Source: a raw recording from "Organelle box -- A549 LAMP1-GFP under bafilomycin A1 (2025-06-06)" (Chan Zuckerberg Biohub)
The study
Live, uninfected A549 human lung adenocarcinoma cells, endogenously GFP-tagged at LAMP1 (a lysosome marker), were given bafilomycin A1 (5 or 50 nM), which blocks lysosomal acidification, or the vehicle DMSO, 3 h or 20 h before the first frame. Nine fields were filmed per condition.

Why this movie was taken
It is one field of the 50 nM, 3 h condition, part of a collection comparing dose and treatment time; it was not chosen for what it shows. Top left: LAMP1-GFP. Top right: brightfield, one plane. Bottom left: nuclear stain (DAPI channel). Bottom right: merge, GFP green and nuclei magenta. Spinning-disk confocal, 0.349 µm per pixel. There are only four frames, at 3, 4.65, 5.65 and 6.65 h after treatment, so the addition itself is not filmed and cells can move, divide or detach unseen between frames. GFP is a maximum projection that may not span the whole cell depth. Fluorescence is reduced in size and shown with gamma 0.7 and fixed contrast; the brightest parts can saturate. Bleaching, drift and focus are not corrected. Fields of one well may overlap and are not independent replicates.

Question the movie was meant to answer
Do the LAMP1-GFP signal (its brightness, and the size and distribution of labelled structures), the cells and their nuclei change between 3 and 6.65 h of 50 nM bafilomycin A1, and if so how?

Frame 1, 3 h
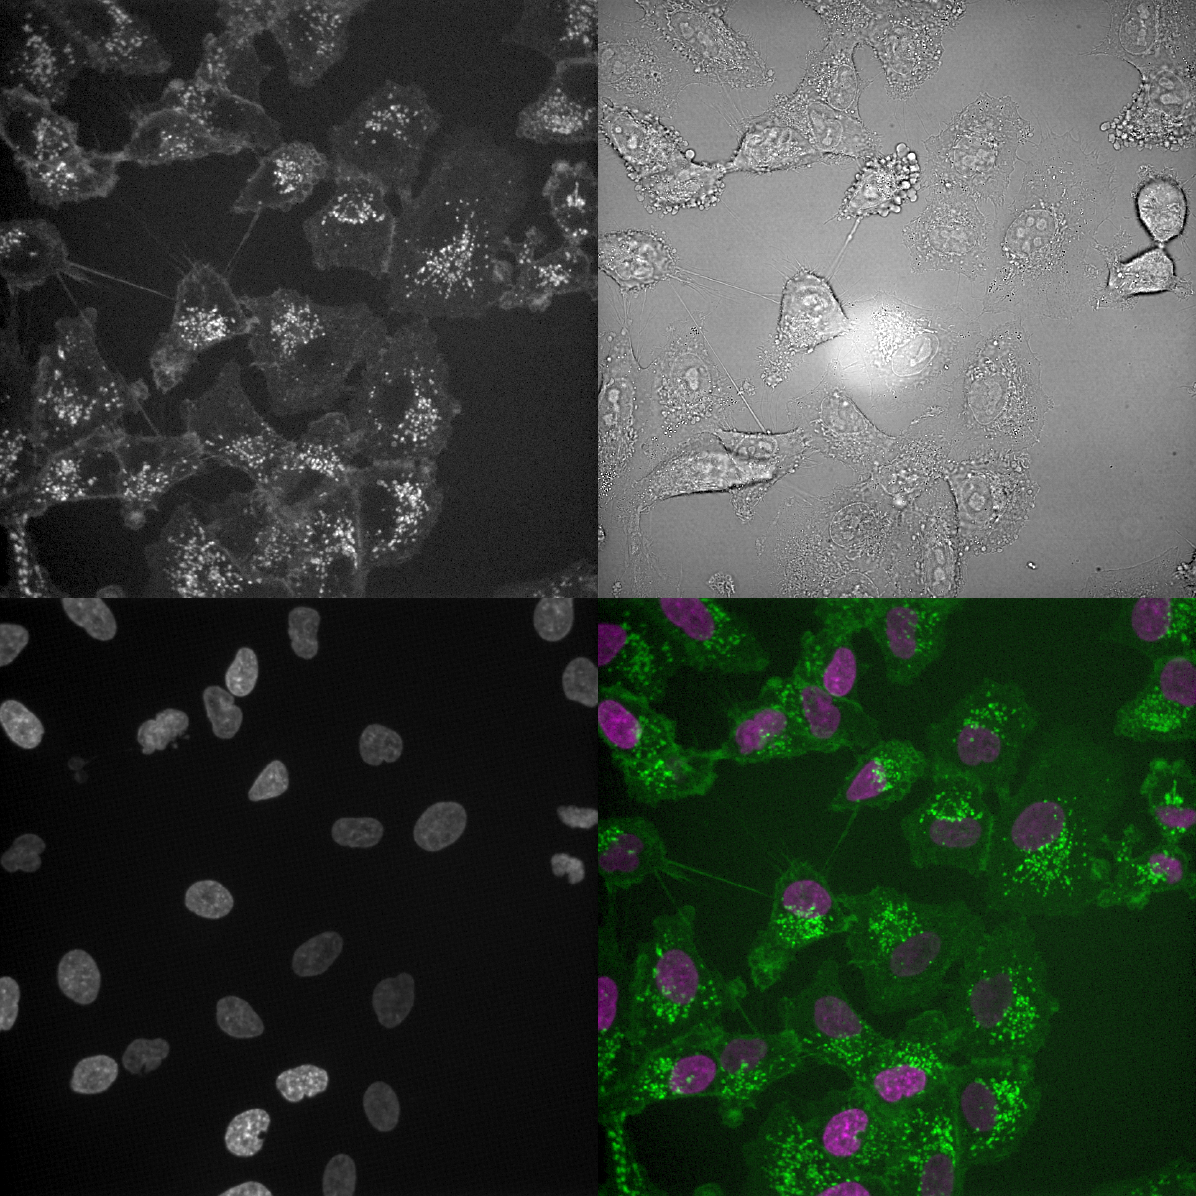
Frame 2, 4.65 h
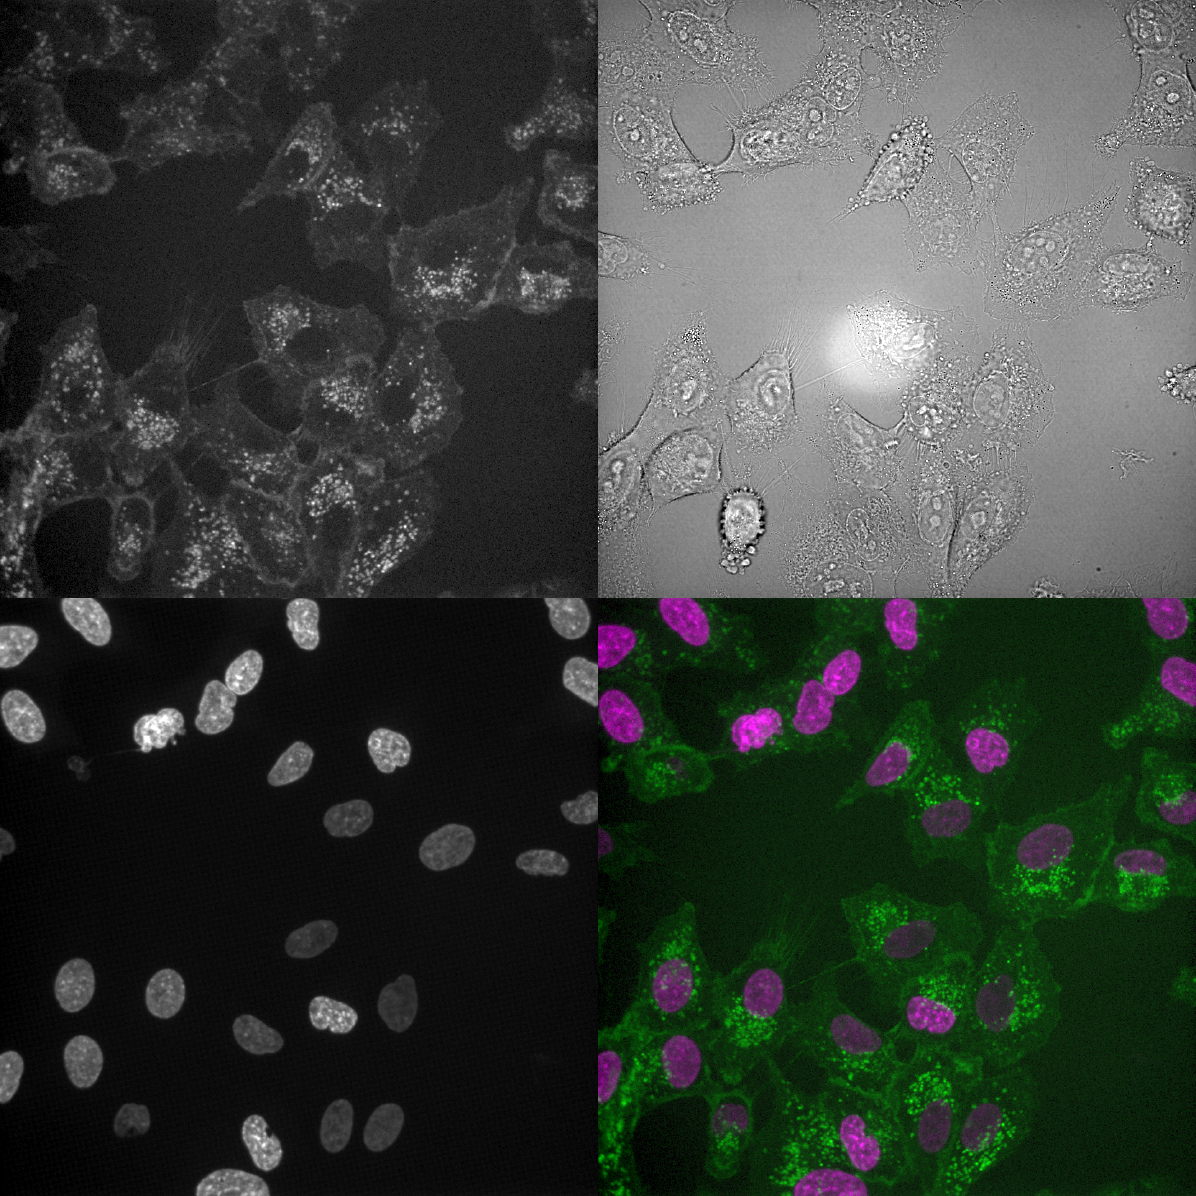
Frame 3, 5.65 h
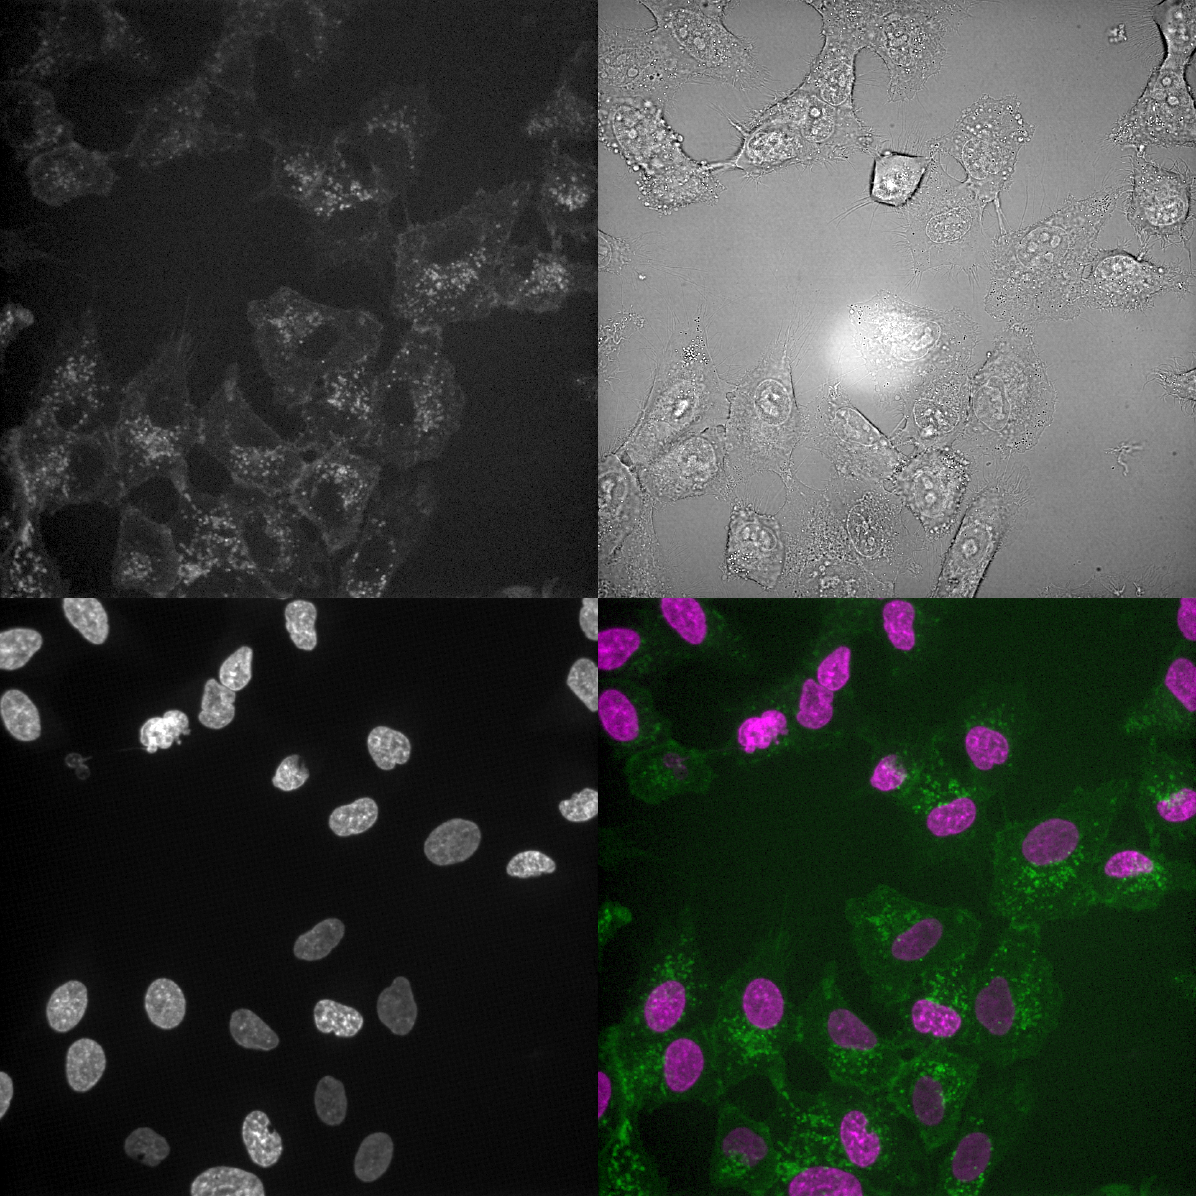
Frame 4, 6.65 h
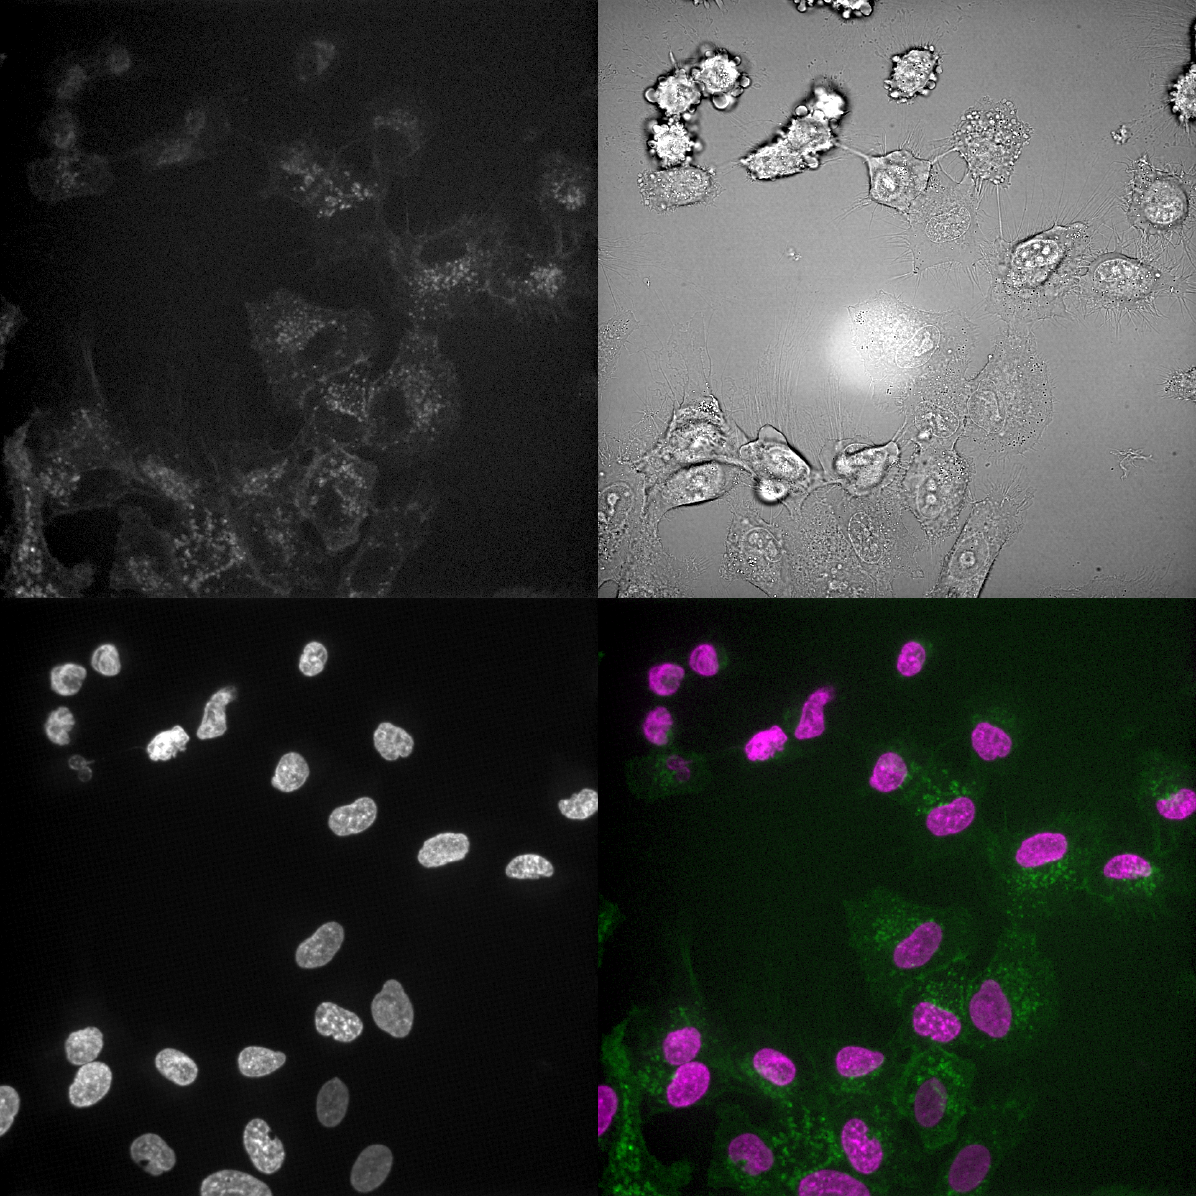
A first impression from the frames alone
A DNA thread links a lobed nucleus to a nearly DNA-free cell that stays attached while its neighbours round up. Seen: a fine DNA-positive thread runs from the lobed nucleus toward small DNA bodies in a separate attached cell that has no full nucleus. The thread is clear at 4.65 and 5.65 h, and a short faint stub may remain at 6.65 h. The spacing between nucleus and bodies hardly changes, even after the lobed cell contracts. The DNA-poor cell still has LAMP1 puncta and does not round up. Known: chromatin bridges can persist into interphase after missegregation. Inference: this is a very unequal division. A cell with little nuclear DNA may escape dye-sensitised damage or lack a nuclear component of the contraction response, and the bridge may act as a mechanical tether.

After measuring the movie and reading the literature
DNA thread links lobed nucleus to DNA-poor cell
A misshapen nucleus and two tiny DNA bodies in a neighbouring cell without a visible full nucleus are joined by a thin dye-stained thread, most likely a known kind of division error; that one cell stays flat while its six nearest nucleated neighbours round up, but one case cannot show why.

First, what is missing. The division was not filmed, no envelope marker or z-stack exists, and no comparison of many DNA-poor cells under one light dose can be made. Origin and cause are therefore inference from 1 structure in 1 field.

In the upper left, a lobed, budded nucleus lies about 31 µm from two small ring-like DNA-dye bodies in a neighbouring cell with its own LAMP1 outline, puncta and no visible full nucleus. Stalks at the nucleus end exceed matched background in 4 of 4 frames, but every tested stretch does so in only 1 of 4, at 4.65 h. At 5.65 h the body-end stretch fails and the middle is marginal. The stalk is narrower than the GFP neck. A shift of about 13 px, fitted by eye to nearby nuclei, puts bodies and stalk inside cell and neck; two automatic estimates disagreed. The bodies hold roughly 2-7% of the lobed nucleus's signal, limited by saturation.

A chromatin bridge after very unequal division is the best reading, about 0.6. Nuclear budding or fragmentation (0.2) and dye-stained cytoplasm in the neck (0.1) remain. The latter matters because faint dye-positive strands follow cell processes in both DMSO movies, though the one measured was weaker. No equivalent thread to a DNA-poor cell was seen in 5 other movies.

At 6.65 h, 6 of 6 nuclei within about 60 µm are in rounded or blebbing cells, while the DNA-poor cell is flat. Across the field only 7 of 26 nuclei are in such cells (by eye), so staying flat is common. Neighbours are not independent. Group rounding also occurs in DMSO. A second DNA-poor cell or fragment, in another field, was already compact. Dye load matched rounding at 4.65 h with 2 automatically matched rounded objects, but not at 5.65 h and not consistently in DMSO. Neither a nuclear requirement nor dye protection is shown; bafilomycin as cause and the tether are untested or unsupported.

Could processing have made this? GFP is a maximum projection and can overlay structures from different depths; the DNA panel's depth is unstated, so overlap cannot be fully excluded. Gamma 0.7 makes faint signal more visible, and size reduction blurs width. Neither should create collinear stalks recurring in separate frames above same-frame background. Four frames cannot show formation.

Nearest opened paper, PMC7347108, already reports persistent interphase bridges and stability of short ones. Left as new is an extreme single example beside an unexplained flat cell. It is a modest lead, best tested with lamin and membrane markers and many cytoplasts under varied dye and light.

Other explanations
1. Interphase nuclear budding or cell fragmentation without unequal mitosis: about 0.2. For: lobed, budded nucleus; neck joins both cells; nuclear herniation yields micronuclei after lamin A/C loss (PMC5120486). Against: no pinching in the four frames. Not excluded.
2. Micronuclei in a DNA-poor cell plus dye-stained cytoplasm or membrane in the neck, not a DNA thread: about 0.1. For: faint strands in both DMSO movies follow thin processes; middle of the line weak. Against: 4.65 h contrast about 7-11 grey levels versus about 2 on the one DMSO strand measured (field_0_1_001000); narrower than the neck; stalk contrast does not keep rising as dye accumulates (5.4, 10.8, 11.3, 5.8).
3. Extracellular DNA or debris: about 0.04. Against: bodies move little and sit within the cell.
4. Full nucleus out of plane: about 0.04. Against: none in brightfield; DNA-panel depth is unstated.
5. Optical, projection or display artefact: about 0.02. Against: background null includes the grid pattern.
6. For flatness alone: chance, adhesion or prior cell state. 19 of 26 nuclei are in unrounded cells. Local clustering (6 of 6) makes it noticeable but cells in a cluster are not independent.
7. Mechanical tether: not supported. Spacing is steady but movement was mostly across the thread; no tension or recoil measured.

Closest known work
Nearest opened: PMC7347108 (passages). Same: chromosome bridges persist in interphase (median about 10 h), under 50 µm rarely break, actomyosin needed for breakage. Differs: engineered bridges; passages read do not describe a daughter with only micronucleus-like bodies or its flatness during neighbour rounding. What is left as new: one extreme, uncaused-here example and an unexplained flat cell.
PMC4718638 (opened passages): bridges persist past mitosis, giving micronuclei and abnormal nuclei; differs by fixed/mitotic analysis.
PMC12940321 (opened passages): review, deformed bridged nuclei under tension; not measured here.
PMC5120486 (opened passages): nuclear herniation and micronuclei; supports rival 1.
PMC11468280 (opened passages): Hoechst inhibits proliferation at 57 nM; its own light settings were not phototoxic. The dye here is unnamed.
PMC10322708 (opened passages): bridges/micronuclei and transcription.
PMC10858565 (opened, search terms gave no match).
Abstract only: PMC2851613 (micronuclei from bridges); PMC7500557 (enucleated cell mechanics); PMC4552846 (anucleate fragments of Dictyostelium and leukocytes bleb), which argues against a general nuclear requirement for blebbing.

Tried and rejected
Dye brightness as predictor of rounding: inconsistent and underpowered. Spacing as a tether test: uninformative. Automatic registration: two methods disagree with the visual 13 px fit and with each other; unshifted, the bodies sit at the cell's upper edge. My first statement that no other movie had threads was too simple: faint strands exist in 2 of 5, both DMSO. Second DNA-poor case: field_0_6_001000 holds a small GFP-positive cell or fragment with DNA specks that is already compact, not flat, against DNA-poor cells staying flat in general (1 of 2); I first called it debris. Could not be run: lamin/BAF stain, z-stack, earlier frames, cytoplasts under controlled dye and light.

